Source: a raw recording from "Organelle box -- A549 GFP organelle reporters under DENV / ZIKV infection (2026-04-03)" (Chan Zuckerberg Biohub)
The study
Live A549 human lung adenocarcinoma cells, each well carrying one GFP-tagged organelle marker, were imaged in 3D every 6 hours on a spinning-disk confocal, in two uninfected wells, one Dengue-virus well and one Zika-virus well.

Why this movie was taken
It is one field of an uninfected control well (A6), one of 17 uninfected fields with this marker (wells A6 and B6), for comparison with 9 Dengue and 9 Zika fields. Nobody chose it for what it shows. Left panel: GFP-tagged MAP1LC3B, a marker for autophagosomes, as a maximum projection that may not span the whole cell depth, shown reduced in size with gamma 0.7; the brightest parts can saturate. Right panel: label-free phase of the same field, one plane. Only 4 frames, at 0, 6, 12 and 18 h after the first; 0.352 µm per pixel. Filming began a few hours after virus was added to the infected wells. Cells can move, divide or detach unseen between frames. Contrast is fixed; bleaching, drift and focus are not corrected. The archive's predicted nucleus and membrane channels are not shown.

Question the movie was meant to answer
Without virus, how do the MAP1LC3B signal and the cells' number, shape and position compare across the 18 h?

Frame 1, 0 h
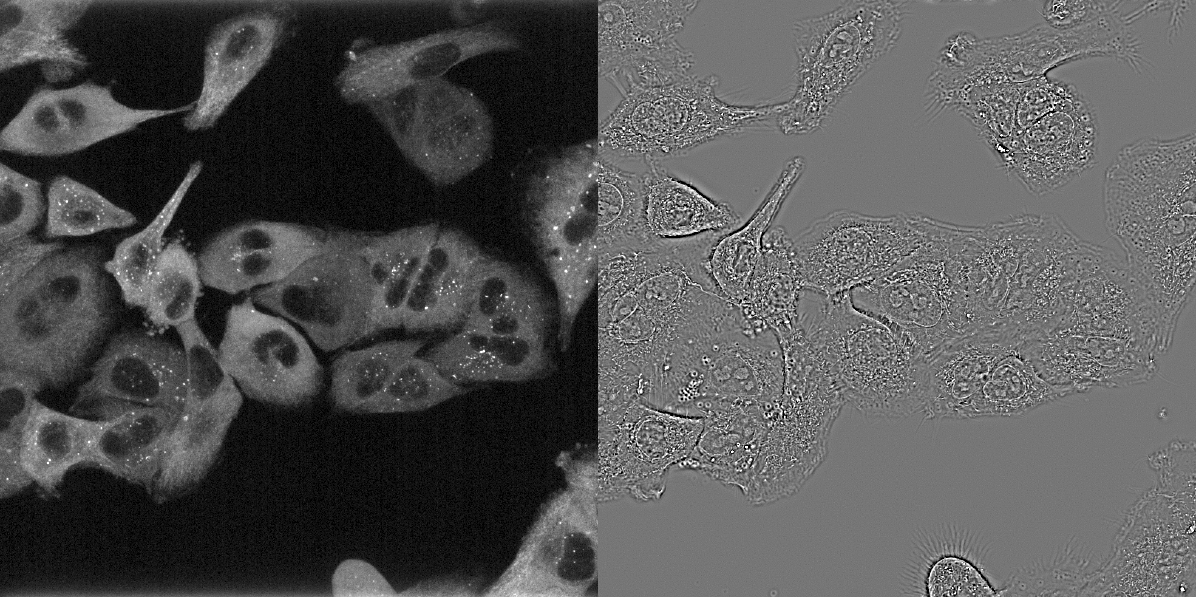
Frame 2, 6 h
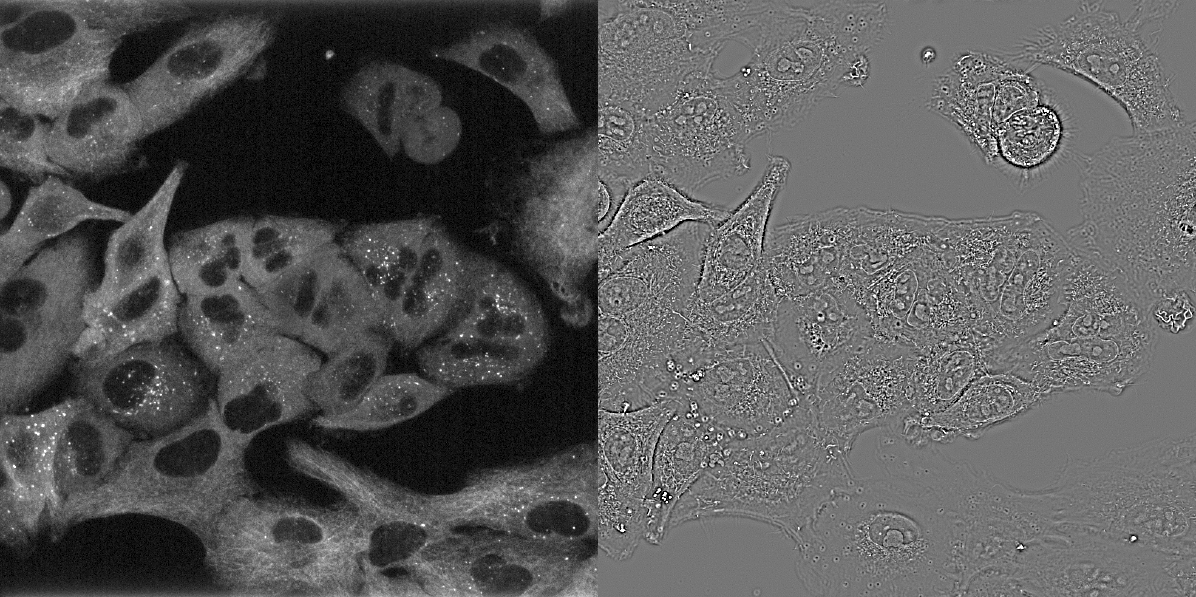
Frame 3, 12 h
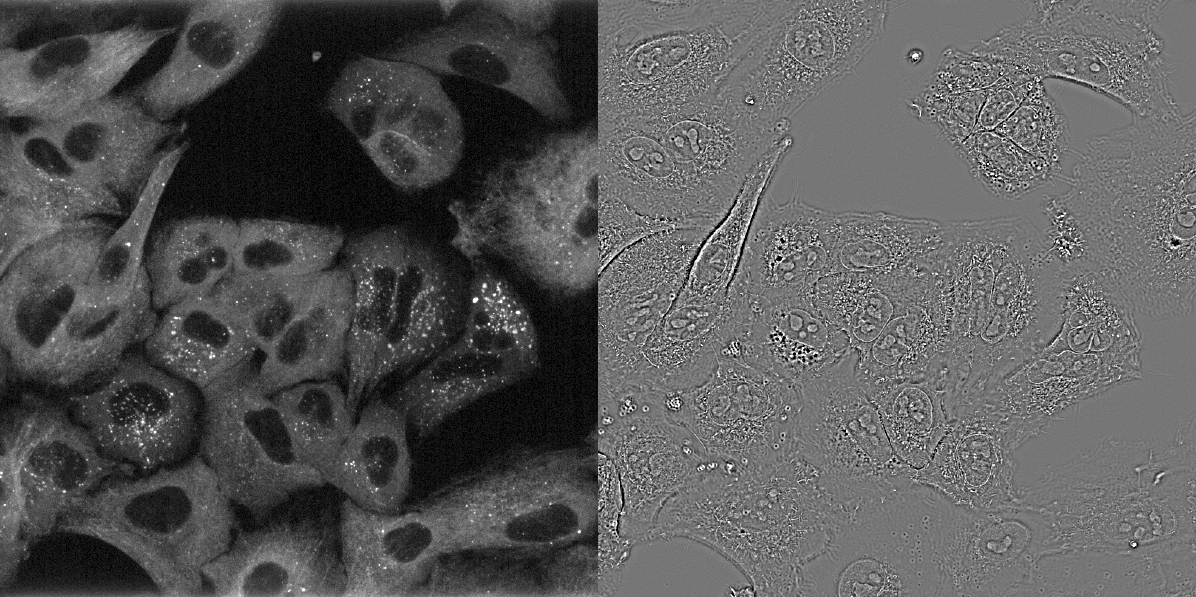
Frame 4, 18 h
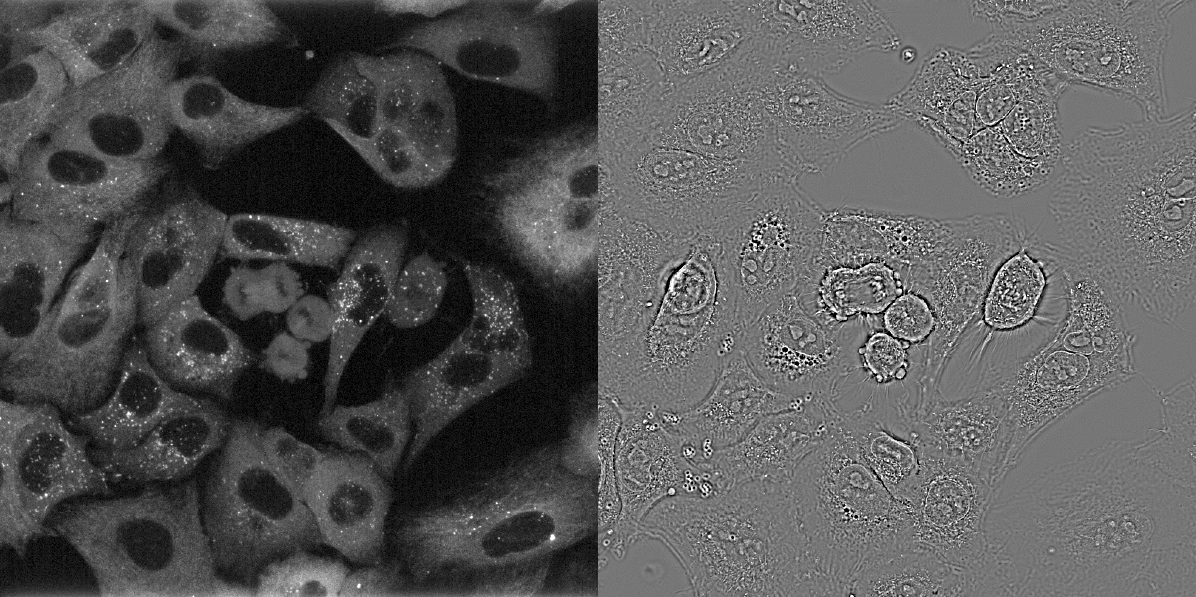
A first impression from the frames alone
Some uninfected cells fill with phase-visible vesicles, and LC3B puncta rise in the same cells but not in step. Seen: coarse, sharp vesicles appear in phase in one island cell by 6 h and become prominent in three by 12-18 h, while neighbours stay fine-grained. LC3B puncta also rise in these cells. In one, the vesicles multiply by 12 h but the puncta rise only by 18 h, and the two structures do not obviously coincide. Known: lipid droplets, lysosomes and lamellar bodies can all look like this, and Dengue is reported to deplete lipid droplets through autophagy. Inference: a vesicle-rich state may come first, with autophagy following as a response such as lipophagy or lysosomal stress. If it arises without virus, it could confound the infected comparison.

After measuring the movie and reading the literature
Vesicles fill three uninfected cells; autophagy link unproven
In one uninfected field, three neighbouring lung cancer cells gain clusters of about 1.5-micrometre vesicles over 12 hours; autophagy spots increase in two of the three, but also in cells without such vesicles, and no clear order or direct overlap is shown.

First, what could not be tested: no focal series, lipid, lysosome or fluid marker is available, so vesicle identity and cause are open; six-hour sampling cannot order rapid events; and a projected GFP image against one phase plane cannot prove separation in depth.

Three of three named cells accumulate coarse vesicles, dark-centred and about 1.5 µm across, beside the nucleus. Detected numbers at 6, 12 and 18 h are 4, 14, 13 in the middle cell, 0, 5, 14 in the upper-left cell and 0, 1, 7 in the top cell, against 0-4 in three chosen neighbours. A looser threshold makes one neighbour overlap with the weaker examples (14 and 10), so the first two cells are secure and the third, whose identity is also uncertain, is less so.

Puncta rise between 6 and 18 h in two of the three cells (5.5 to 10.6 and 5.8 to 12.2 per 1000 pixels), not in the third (8.3 to 7.4). Two vesicle-poor neighbours rise less over that span, though all three neighbours rise from 6 to 12 h; the field as a whole is flat. The described lag rests on the upper-left cell, where puncta fall and then return to their starting density (p=0.11 for the return). That is not evidence that vesicles trigger autophagy, nor does it show that the two are unrelated.

Overlap is at chance: 19 of 140 puncta on vesicle centres, 17.5 expected, with good power only for excesses near 20%. GFP is lower at vesicle centres than around them, as expected of bodies lacking cytosol. Against a clean separation, the surrounding ring is slightly bright (p=0.025) and puncta are enriched in the vesicle zone in four of five cell-frames. Shared perinuclear position, a partial rim, or close contact would each fit. Across four uninfected movies the tile association is weak (pooled r=0.087) and vanishes once phase texture is allowed for.

Because dense nucleoli are bright in the same image, dark vesicles are more likely watery endocytic or lysosomal vacuoles than lipid droplets, which are recognised by high refractive index (PMC12919655). This is inference; out-of-focus droplets and lysosome-related bodies remain possible.

One of five other movies, an uninfected field of the other well, has a clear further example; two are doubtful. This is too little for a frequency or an infection comparison.

The record does not mention vesicles, and no paper was found. The nearest opened paper shows drug-induced vacuoles in A549, and vacuoles separate from GFP-LC3 in MCF7 (PMC9267113). What remains is an untreated, sporadic case of a familiar morphology. The archive's LAMP1 and PNPLA2 lines and full phase volumes are the next test.

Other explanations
1. Lipid droplets, about 30%. For: round, clustered, perinuclear, common in culture. Against: expected bright in focus, since they are identified by high refractive index (PMC12919655). Not excluded without a focal series.
2. Lamellar bodies or related lysosomal organelles, about 15%. For: the weak bright GFP ring around vesicles (p=0.025) and puncta close by; LC3B lies on lamellar body membranes in mouse type 2 cells (PMC8771840). Against: expected dense; no strong coat seen.
3. Focus artefact, about 10%. For: focus drifts and only one phase plane is shown. Against: M and L show vesicles at two times while neighbours in the same plane do not at the stricter thresholds.
4. Vesicles first, then autophagy (the reader's idea; separate from the identity question), about 12%. For: R and M gain puncta along with vesicles; puncta are enriched near vesicles. Against: no gain in L over 6-18 h, no lag in M, neighbours rise from 6 to 12 h, weak tile association that vanishes when phase texture is allowed for, overlap at chance. Six-hour sampling could miss a short response.
5. Vacuolation before death: not tested; M and L remain flat and attached at 18 h.

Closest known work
Nearest: PMC9267113 (passages opened). Jaspine B gives macropinocytic vacuoles and raised LC3-II in A549; in MCF7 cells vacuoles and GFP-LC3 puncta did not colocalise. Same: vacuoles in A549, little overlap with puncta. Differs: drug-induced and lethal, identified by tracer; here sporadic, untreated, unidentified. What is left as new is only that untreated, sporadic occurrence.
PMC12919655 (passages opened): lipid droplets recognised label-free by high index; endothelial cells, true index maps.
PMC8771840 (passages opened): LC3B on lamellar bodies, mouse type 2 cells.
PMC3185800 (passages opened): review; Dengue autophagosomes colocalise with lipid droplets and deplete them. Differs: infected cells, identified droplets.
PMC5342458 (abstract only): vacuolization is a well-known morphology after pathogens or compounds.
PMC10720203, PMC8771556 (abstracts only): methuosis-like death and raised macropinocytosis in KRAS-mutant cancer.

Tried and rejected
Automatic search for vesicle-filled cells in 6 movies: found M and L at 12 h, and M, L and R at 18 h, but most other hits were cell edges, blebs, debris and rounded cells, and it missed the B6_8 cluster; so no prevalence and no infection comparison. Per cell-frame, centre-minus-ring GFP was below the null in 2 of 5 (M 18 h marginally, L 12 h). A first version of this report said puncta are unrelated and rise equally in neighbours; the 6-18 h comparison, zone enrichment and ring test do not support saying so. It also said there is no LC3B coat; the ring test leaves that open. Outlines were hand-drawn and neighbours hand-chosen, not blind. Linear GFP is the displayed grey with gamma 0.7 inverted.
Could projection or excerpting have produced it? GFP is a maximum projection and phase is one plane, so puncta above or below can fall on, or hide beside, a vesicle: chance overlap here does not prove separation in 3D. Projection cannot create the phase vesicles, but the chosen plane may hide vesicles in other cells. Four frames cannot order events within 6 h.

